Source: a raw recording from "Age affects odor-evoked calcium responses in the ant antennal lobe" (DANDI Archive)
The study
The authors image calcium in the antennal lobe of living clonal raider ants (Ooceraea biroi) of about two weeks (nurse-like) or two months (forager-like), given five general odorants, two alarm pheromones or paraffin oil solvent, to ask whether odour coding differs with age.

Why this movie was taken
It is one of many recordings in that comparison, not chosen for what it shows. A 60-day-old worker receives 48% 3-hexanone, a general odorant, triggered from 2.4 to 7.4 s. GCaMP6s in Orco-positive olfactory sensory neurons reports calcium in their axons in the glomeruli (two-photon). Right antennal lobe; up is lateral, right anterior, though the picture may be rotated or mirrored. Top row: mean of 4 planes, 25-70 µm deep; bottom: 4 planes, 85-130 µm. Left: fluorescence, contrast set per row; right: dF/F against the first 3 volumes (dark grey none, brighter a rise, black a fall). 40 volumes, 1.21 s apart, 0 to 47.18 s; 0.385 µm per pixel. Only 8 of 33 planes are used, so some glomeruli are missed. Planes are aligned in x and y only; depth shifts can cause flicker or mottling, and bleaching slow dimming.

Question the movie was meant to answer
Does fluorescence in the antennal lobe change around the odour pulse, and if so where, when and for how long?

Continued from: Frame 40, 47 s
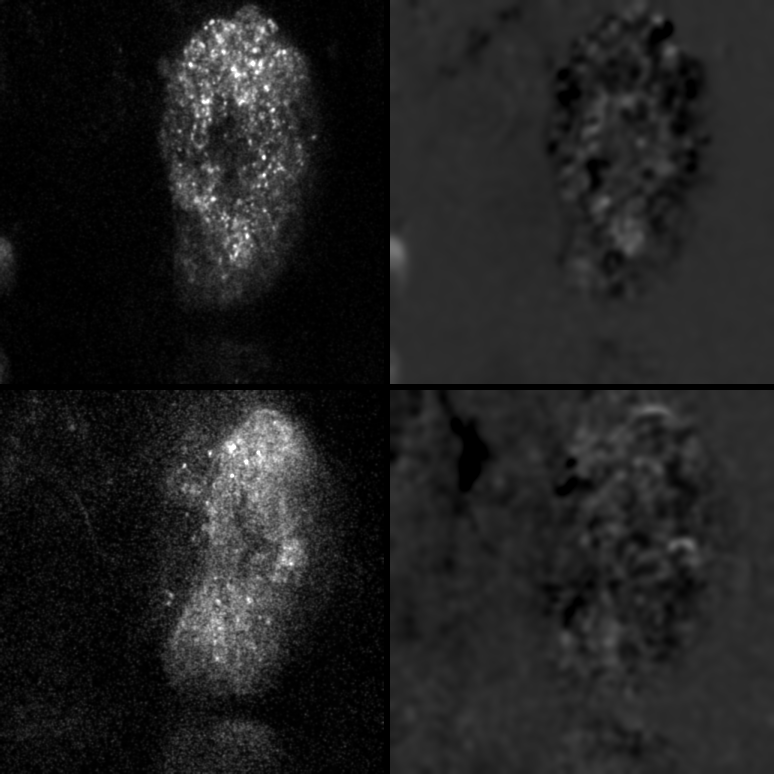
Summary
Orco-positive sensory neurons carry odour signals from the antenna to the antennal lobe. In insects generally, axons sharing a receptor converge on one glomerulus, and GCaMP6s reports calcium in their terminals. The lobe began without a glomerulus-sized rise. After 3-hexanone was triggered at 2.4 s, terminals in one compact lateral-anterior glomerulus, in the deeper planes, began loading with calcium at about 5-6 s. Their signal neared 90% above rest at 8 s, soon after the pulse ended, peaked at about 115% near 12 s, then fell slowly: about half the peak at 22 s, a third at 28 s, a quarter at 34 s and barely separable from the mottling at 47 s. A small neighbour just medial to it, a ring farther medially and a patch near the medial-anterior end rose and fell on a similar schedule, more weakly, and probably mark further odour input. Prolonged firing or lingering odour probably sustained the calcium, since GCaMP6s alone usually decays faster. Tissue displacement from about 4 s, marked by a darkening process outside the lobe, could produce the lateral arc, the slow shallower medial patch and part of what remains of the ring.

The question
Largely yes. Fluorescence changes around the pulse: terminals of one lateral-anterior glomerulus in the deeper planes brighten from about 5-6 s, peak near 12 s and lose two thirds of the signal by 28 s. The 0 and 8 s frames show the rise; 22, 34 and 47 s show the decay. The small neighbour, the ring and the medial-anterior patch change with it. All four recur at the same places and times in a second 3-hexanone recording from this ant. When the same ant received the alarm pheromone 4-methyl-3-heptanone, the lateral-anterior glomerulus, its neighbour and the medial-anterior patch stayed near rest, so their responses are not simply a reaction to the air pulse. The exact end is unclear because lobe-wide movement makes the weak residue flicker. Shallower planes show no convincing odour-timed response. Two other 60-61-day ants responded to 3-hexanone over much more of their deeper labelled area, so this sparse pattern may not be typical. With 25 planes unused and no solvent recording, the full number of responding glomeruli remains open.

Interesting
1. Calcium in the lateral-anterior terminals was still a third of its peak 20 s after the trigger ended. Receptor neurons may keep firing, or odour may linger; in flies, terminal calcium stays high through long odours although antennal firing adapts (PMC6581506). I am confident of the slow decay, not its cause. Antennal recordings with a photoionization detector measuring odour, across concentrations and solvent, would separate these.

2. The ring lies where 4-methyl-3-heptanone filled a rounded glomerulus in the same ant. The general odorant, also a ketone, may weakly drive terminals in the outer part of that alarm-responsive glomerulus, or may drive small glomeruli around it. Confidence is high that the place responds, low about which. Both odours in one session, at fine depth steps with a calcium-insensitive marker, would tell.

3. A rounded spot just beyond the lobe's medial edge brightened by 8 s, weakened by 15 s and was at rest by 22 s, sooner than the main glomerulus; it recurred, more weakly, in the second recording. It could be input to the neighbouring left antennal lobe, or an optical ghost. Confidence is low. Imaging across the midline while stimulating one antenna would test it.

